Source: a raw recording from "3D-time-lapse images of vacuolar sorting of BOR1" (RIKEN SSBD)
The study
BOR1 is a plasma-membrane borate exporter of Arabidopsis roots whose trafficking depends on boron supply. The authors ask whether the adaptor complexes AP-3 and AP-4 take part in its vacuolar sorting, comparing wild-type controls with ap3 and ap4 subunit mutants after a shift from 0.5 to 100 µM boric acid.

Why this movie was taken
It is the ap3b-1 series (no AP-3 beta subunit), one of several taken for comparison between genotypes. It shows root epidermis of a living 4-day-old seedling expressing BOR1-GFP from the BOR1 promoter without its 5'UTR, which mediates boron-dependent translational repression. Left: BOR1-GFP, grey. Right: same field, BOR1-GFP green, membrane and endocytosis dye FM4-64 magenta (staining time unknown). Transfer to 100 µM is time 0, before the first frame. Nine frames: nominally 3, 15, 30, 45, 60, 75, 90, 105 and 120 min; frames 6 and 8 (75 and 105 min) are black placeholders without data. Single confocal plane, 23 °C; each panel 160 µm wide, 0.268 µm per pixel. Snapshots were refocused by hand and are not aligned, so position, tilt and focal plane can jump and single puncta cannot be followed. Laser power, gain and display contrast are constant; no bleach correction; lightly smoothed and shrunk. Absolute brightness is not comparable between movies.

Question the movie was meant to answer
In a root lacking the AP-3 beta subunit, where is BOR1-GFP in the epidermal cells after the shift to high boron, and do its distribution and intensity change over two hours?

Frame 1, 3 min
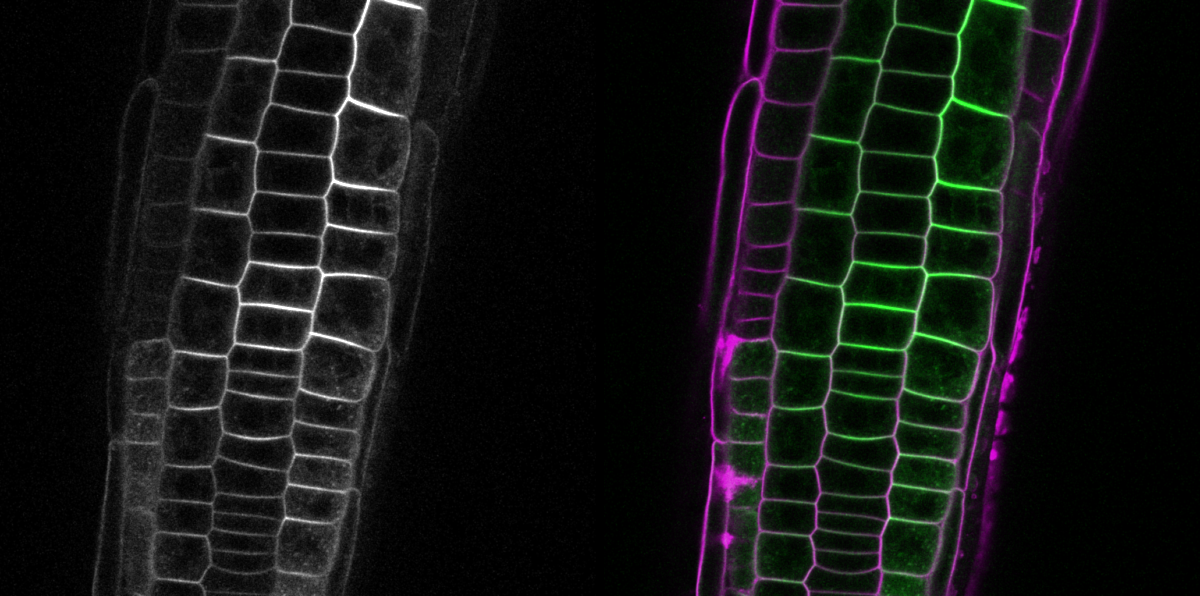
This is the epidermis near an Arabidopsis root tip, where files of short, probably still dividing cells lie beneath lateral root cap cells. BOR1 exports borate across the plasma membrane, loading boron toward the stele when it is scarce. Boron is toxic in excess, so high supply triggers removal: in earlier work, BOR1 is ubiquitinated, endocytosed through the trans-Golgi network/early endosome, and carried by multivesicular bodies to the vacuole for degradation. AP-3 is a cargo-sorting complex in vacuolar trafficking. These cells lack its beta subunit, which tests whether BOR1 needs it. Without the 5'UTR, boron cannot repress translation through that element, so loss of signal would mainly reflect protein turnover, although synthesis and bleaching still contribute.

At 3 min BOR1 is still mostly at the plasma membrane, coinciding with the FM4-64 outline. It is strongest at the transverse membranes between cells of a file and weaker along many side membranes; the stele-facing membrane, where BOR1 is known to be enriched, is probably out of this plane. Fine puncta and a faint haze inside some cells are probably endosomal or secretory BOR1. FM4-64 itself shows little internal label. BOR1 therefore reaches the surface without AP-3 beta, and massive internalization is not yet evident. Levels vary between files, and root cap cells have little.

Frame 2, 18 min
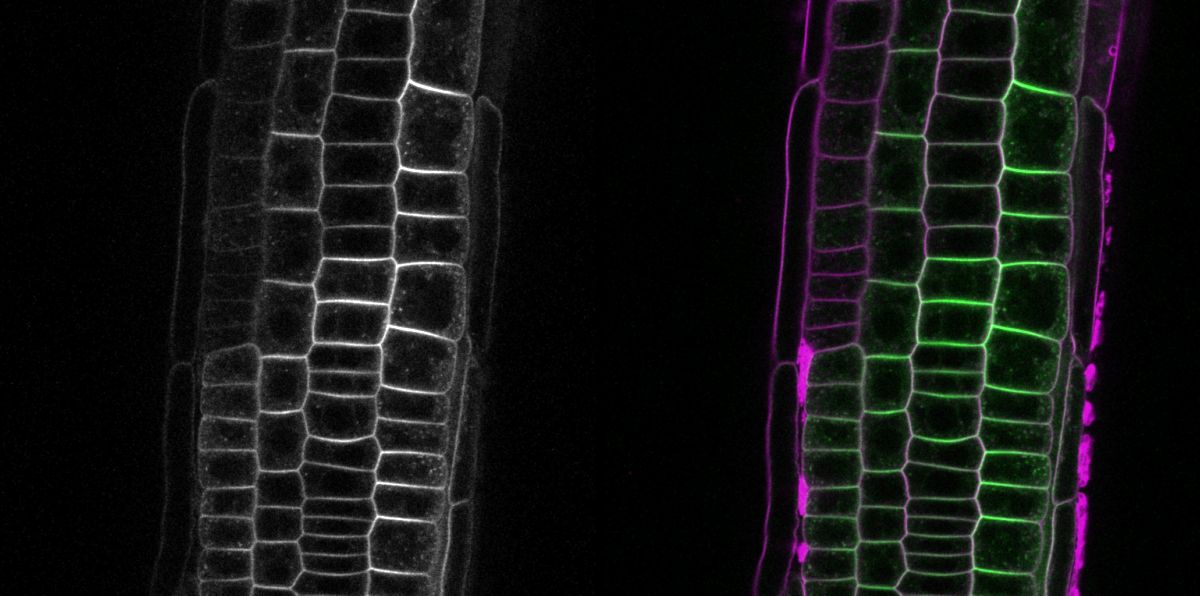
BOR1 is probably starting to enter endosomes, while most of it remains at the plasma membrane. By this second snapshot (nominally 15 min), many epidermal cells have more distinct BOR1 puncta in the cytoplasm, clearest in the brightest file and often near its outer side, where a diffuse haze was more prominent before. FM4-64 spots now also appear inside many cells, and more than half of the clear BOR1 puncta lie on one, usually faint, so many puncta are probably endocytic. The likely compartments are the trans-Golgi network/early endosome and multivesicular bodies, though neither is marked here and newly made BOR1 could contribute. The refocus also sharpened small structures, so the increase in puncta is only suggestive.

Surface loss may be starting too. The transverse membranes of the upper central cells and of the larger-celled file on their dimmer side carry roughly a quarter less BOR1 than at 3 min, although FM4-64 in these files has not weakened. Bleaching could share in this, and some walls nearer the tip gained signal as the plane changed. No vacuole-sized compartment fills with signal. Early internalization therefore seems possible without AP-3 beta, but this says nothing yet about delivery to the vacuole, where a sorting defect might show.

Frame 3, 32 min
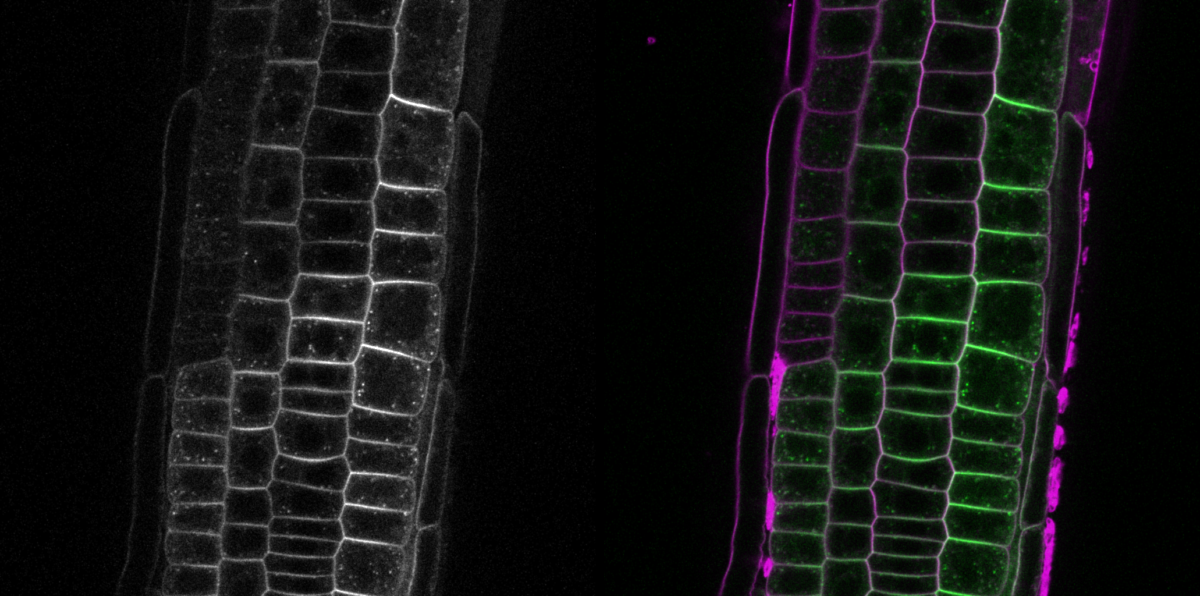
BOR1 is now accumulating in endosomes, so boron-induced internalization appears to be under way without AP-3 beta. Recognizably the same cells contain brighter, more discrete BOR1 puncta than at 18 min, now in several files, including cells that had shown mostly haze. They lie in the cytoplasm near the cell edges and around the dark central region, probably the nucleus. This spread across files strengthens the tentative reading of the last note, although refocusing may still sharpen some spots.

Many BOR1 puncta, including most of the brightest, carry FM4-64 above the local background, but only weakly, and BOR1 and dye brightness hardly match from punctum to punctum. They therefore probably lie on the endocytic route. The brightest may be multivesicular bodies where BOR1 has been concentrated, though newly made BOR1 at the trans-Golgi network could look similar.

The transverse membranes remain the strongest sites, but have lost about a fifth of their BOR1 since 18 min, as expected if removal outpaces resupply; bleaching or tilt could contribute. Loss is uneven: the upper central cells have only about half their 3 min level, while the brightest large-celled file has kept about three-quarters in its upper cells. No vacuole-like lumen has filled with GFP, so the step at which AP-3 might matter remains untested.

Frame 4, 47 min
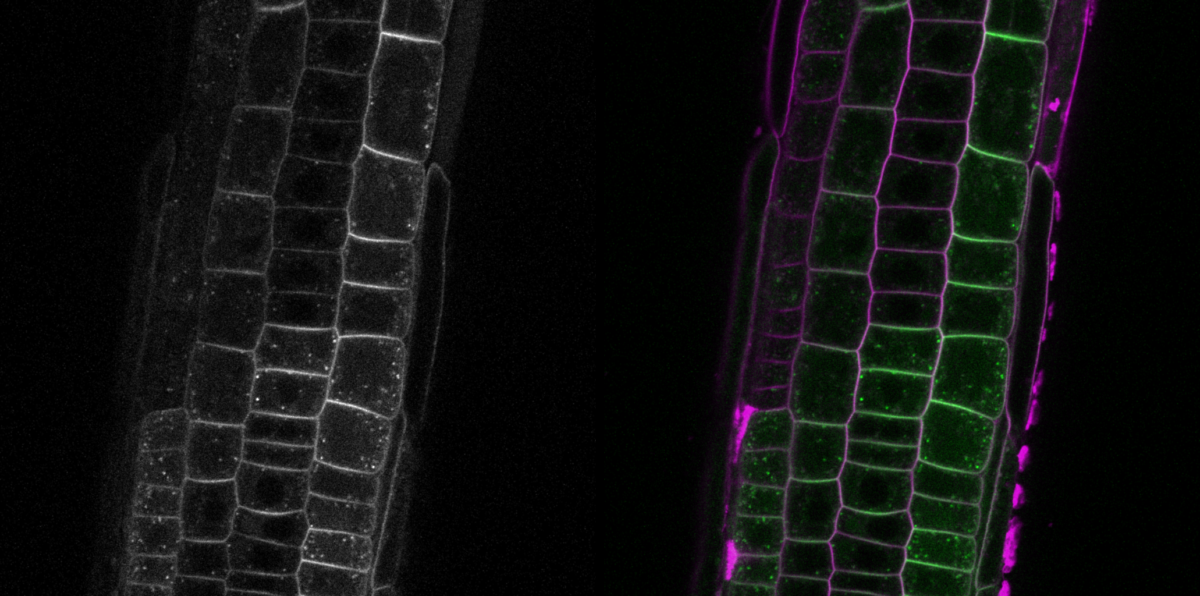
BOR1 is still shifting from the plasma membrane into endosomes, and the surface loss is now easier to see. The transverse membranes of the brightest files have dimmed since 32 min, while FM4-64 still outlines most of the same cells clearly. Puncta in those cells remain bright, some even larger or brighter, so bleaching or a general focus loss is unlikely to explain all the dimming. The outermost file on one side did drift out of focus and cannot be compared.

Puncta have not obviously multiplied. Endosomes may be filling about as fast as they empty, or multivesicular bodies may be fusing or gaining cargo; these snapshots cannot separate the two. Most puncta still lack strong FM4-64.

Removal from the surface therefore appears to proceed without AP-3 beta. The diffuse interior signal in some cells was there earlier and has no clear vacuolar outline, so it is not evidence of delivery to the lumen. GFP may also fade in an acidic vacuole.

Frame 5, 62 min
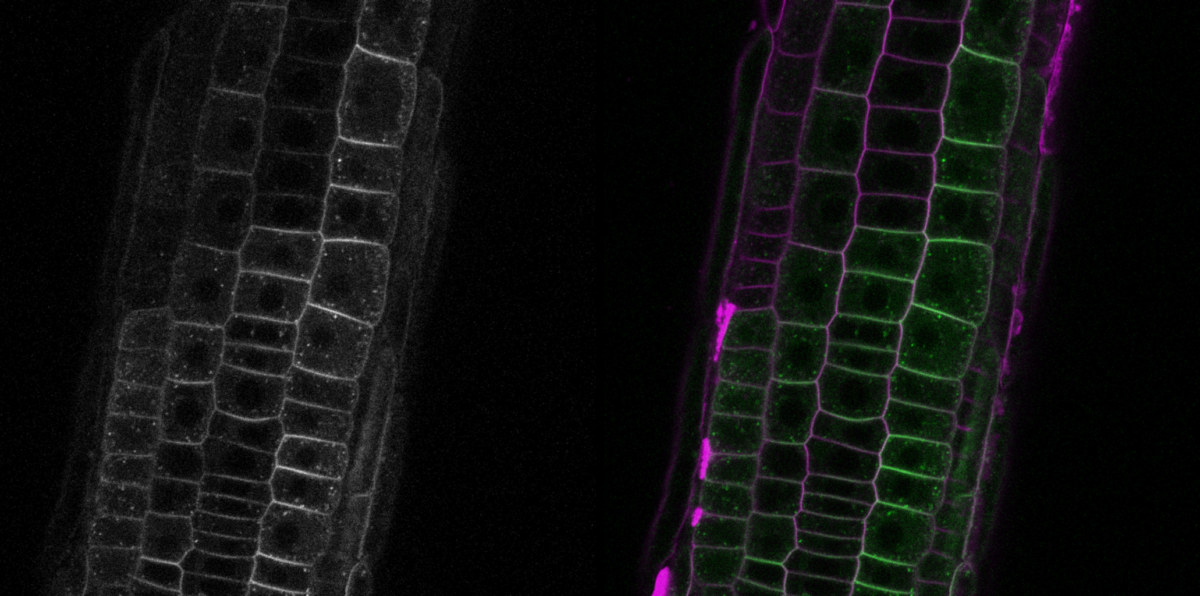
The plasma membrane keeps losing BOR1 while the endosomal pool has stopped growing and is probably just past its peak. In cells recognizable from 47 min, which now lie farther up the field, the transverse membranes have dimmed again, to roughly a quarter to a half of their 3 min level depending on the file. Puncta are about as numerous as at 47 min, but the brightest have faded, notably in the short cells beside the root cap and in the bright central cells. In the large-celled files on either side of the central one, several groups of cells keep puncta as bright as before. Endosomes may be emptying about as fast as endocytosis fills them, which would argue against a complete block in these cells without AP-3 beta.

The optical section has also changed, however: round, dark nuclei are clearer in many cells, so some bright cortical puncta may simply lie outside this deeper plane. Bleaching could add to the dimming.

These nuclei support the earlier identification of the dark centres. The haze around them is extranuclear, but could be endomembranes, fine vacuoles or blur; it outlines no vacuolar lumen. FM4-64 still marks mainly cell outlines and small spots. Tilt has brought another file of short cells, probably epidermal, into view beside the root cap, so signal there is not newly gained.

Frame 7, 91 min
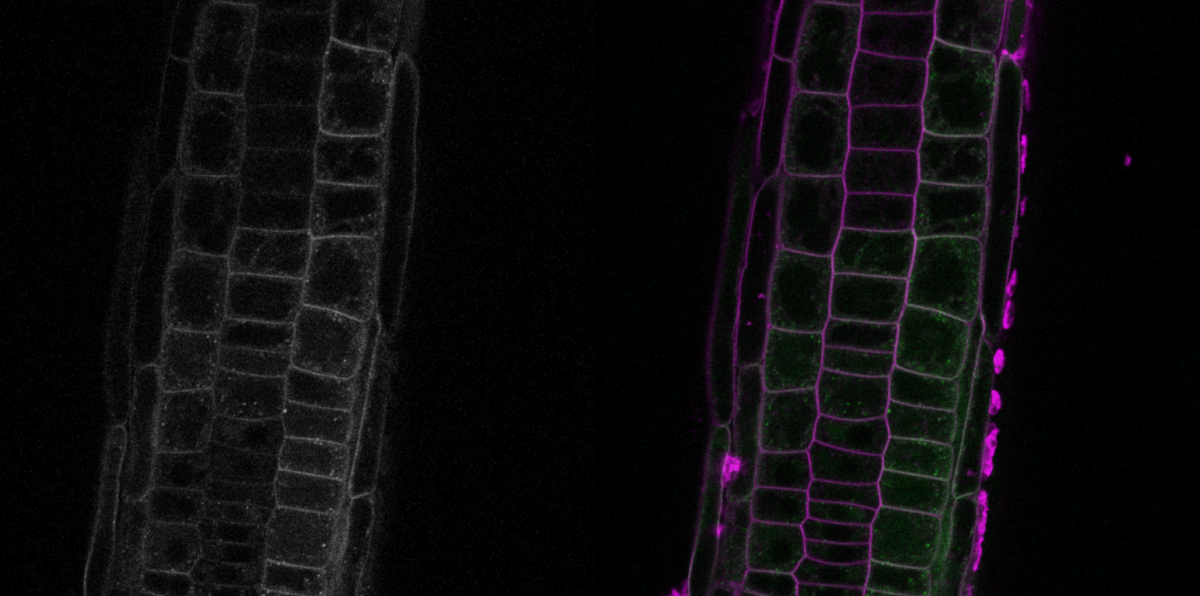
BOR1 continues to be cleared, now from both surface and endosomes. In the same cells, the transverse membranes have lost roughly half of the BOR1 they held at 62 min, while FM4-64 outlines the files as strongly as before. Bright puncta in the cells still in plane have also fallen by about half, though small groups persist, notably in one central cell. Falling surface and endosomal pools together fit endosomes emptying faster than endocytosis refills them. This supports onward transport and turnover without AP-3 beta, although GFP bleaching could still contribute.

The section has shifted: the short cells beside the root cap on one side have left the plane, so their loss cannot be scored. FM4-64 now also draws fine curved membranes inside many cells, bounding irregular dark spaces. These membranes are probably tonoplast, so many of the spaces are vacuoles rather than nuclei, with cytoplasm in the rim and strands between them; the dye would have reached the end of the endocytic route without AP-3 beta. The remaining BOR1 lies in that cytoplasm, with only faint signal along some strands. The vacuoles show no bright GFP. In earlier work BOR1-GFP accumulated visibly in the vacuole when plants were kept in the dark, because light favours loss of GFP there (PMC8136889), so a dark lumen does not exclude delivery, which remains inferred.

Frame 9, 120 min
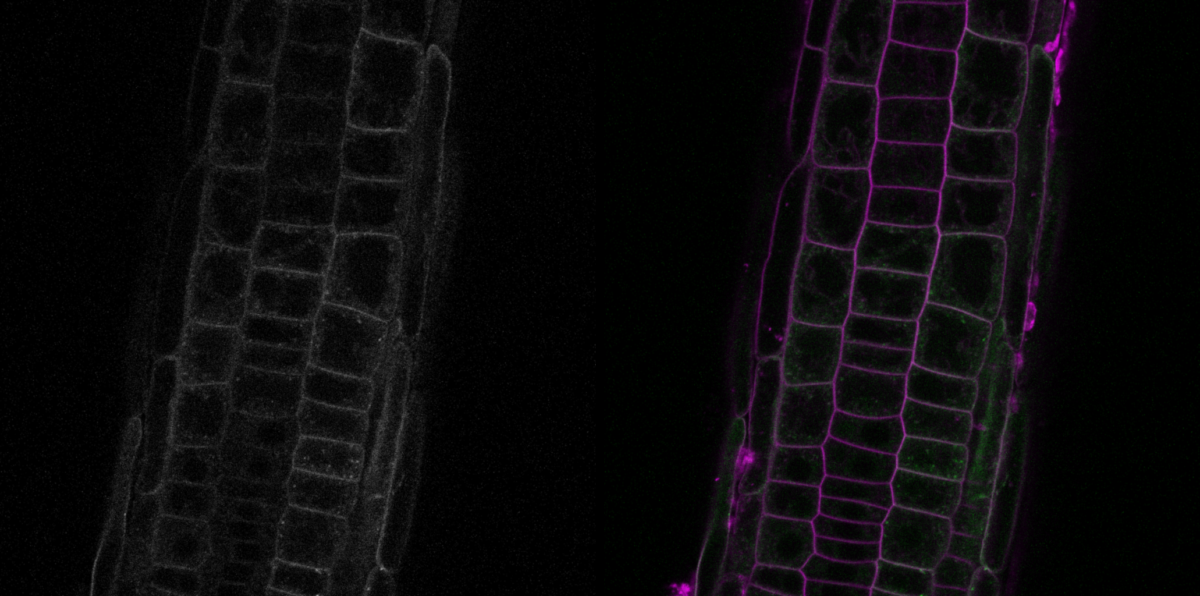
BOR1 clearance has continued, with the surface pool now near its end. The transverse membranes have lost only a further quarter to a third since 91 min and average about a tenth to a fifth of their 3 min BOR1, while FM4-64 still outlines the same cells. Puncta have about halved in number across the larger cells but remain distinct in a short cell of the brightest file, so endosomal BOR1 is not exhausted.

The curved internal membranes carrying FM4-64 are more extensive than at 91 min, forming loops and folds around dark spaces in several large cells. This strengthens their reading as tonoplast, with strands of cytoplasm between vacuoles, and fits dye having reached the end of the endocytic route without AP-3 beta. Weak GFP accompanies some of them, but this is too faint to show BOR1 on the tonoplast. The enclosed dark spaces still show no bright GFP. Haze beside the root cap comes from another file of short cells brought back into view by tilt.

Over two hours, BOR1 left the surface, passed through a punctate stage and declined. AP-3 beta thus appears dispensable for internalization and substantial loss, but bleaching, unproven lumenal delivery and the single root leave subtler sorting delays possible.

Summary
BOR1 exports borate from root cells. In earlier work, high boron sent it from the plasma membrane through endosomes to the vacuole for degradation. Without the 5'UTR's boron-dependent repression, loss of BOR1-GFP here mainly suggests protein turnover, with bleaching and changes in synthesis still possible.

At 3 min, BOR1 lay mostly at the plasma membrane of ap3b-1 epidermal cells, strongest at transverse membranes, so it reaches the surface without AP-3 beta. Puncta became more distinct at 18 min, when some transverse membranes had already dimmed, and were bright in several files by 32 min. Many carried weak FM4-64, as expected of endosomes. By 47 min the surface had dimmed clearly while puncta stayed bright. At 62 min puncta were still about as numerous, though the brightest had weakened; by 91 min both pools had fallen, and at 120 min weak membrane signal and scattered puncta remained. FM4-64 kept outlining the files and by 91 min also marked internal membranes, probably tonoplast. Endosomes probably passed BOR1 onward for degradation, but no vacuolar lumen visibly filled with GFP, so that last step is inferred.

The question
Partly answered. BOR1-GFP starts mainly at the plasma membrane (3 min), becomes prominent in cytoplasmic puncta while the surface dims (32 to 62 min), then declines in both places (91 and 120 min). Transverse membranes fell, by file, to about 40 to 60% of their 3 min signal at 47 min and 8 to 18% at 120 min. The wild-type movie of the same set follows the same sequence (about 40 to 70%, then 5 to 11%). AP-3 beta is therefore not strictly required for surface delivery, apparent internalization or substantial signal loss. Arrival in the vacuole is not shown: dark lumens could reflect degradation, GFP loss in the lit vacuole (PMC8136889), acid quenching or no delivery. Bleaching, tilt and changed focus prevent a reliable rate, and there are no images at 75 or 105 min. With one root per genotype, a partial sorting defect or delay cannot be excluded.

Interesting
1. Cells lose BOR1 at different speeds. Upper cells of the central file began with less than half the transverse signal of the brightest large-celled file and kept about half of it at 32 min and a fifth at 47 min; upper cells of that bright file kept about three-quarters, then a half. Lower, brighter cells of the central file behaved more like the bright file, so file identity alone does not explain it. Bleaching at one laser setting would not easily do so either; starting amount, cell age or local boron might. The difference is clear, its cause unknown. Test: a file-identity marker, z-stacks and decay normalized to each cell's start.

2. Transverse membranes held more BOR1 than side membranes at 3 min, about 2.5 times as much relative to FM4-64. They may receive more BOR1 or remove it more slowly. The enrichment is clear in this plane; the mechanism is a guess. Test: three-dimensional BOR1/FM4-64 ratios and photobleaching recovery on each face.

3. About half of the clear puncta carried FM4-64 above background, but BOR1 and dye brightness hardly matched, and some puncta persisted at 120 min in a short cell. Dye-poor puncta could be multivesicular bodies, newly made BOR1 or slowly emptying endosomes. Confidence is low. Test: compartment markers and photoconvertible BOR1, with wild type and complemented ap3b-1.

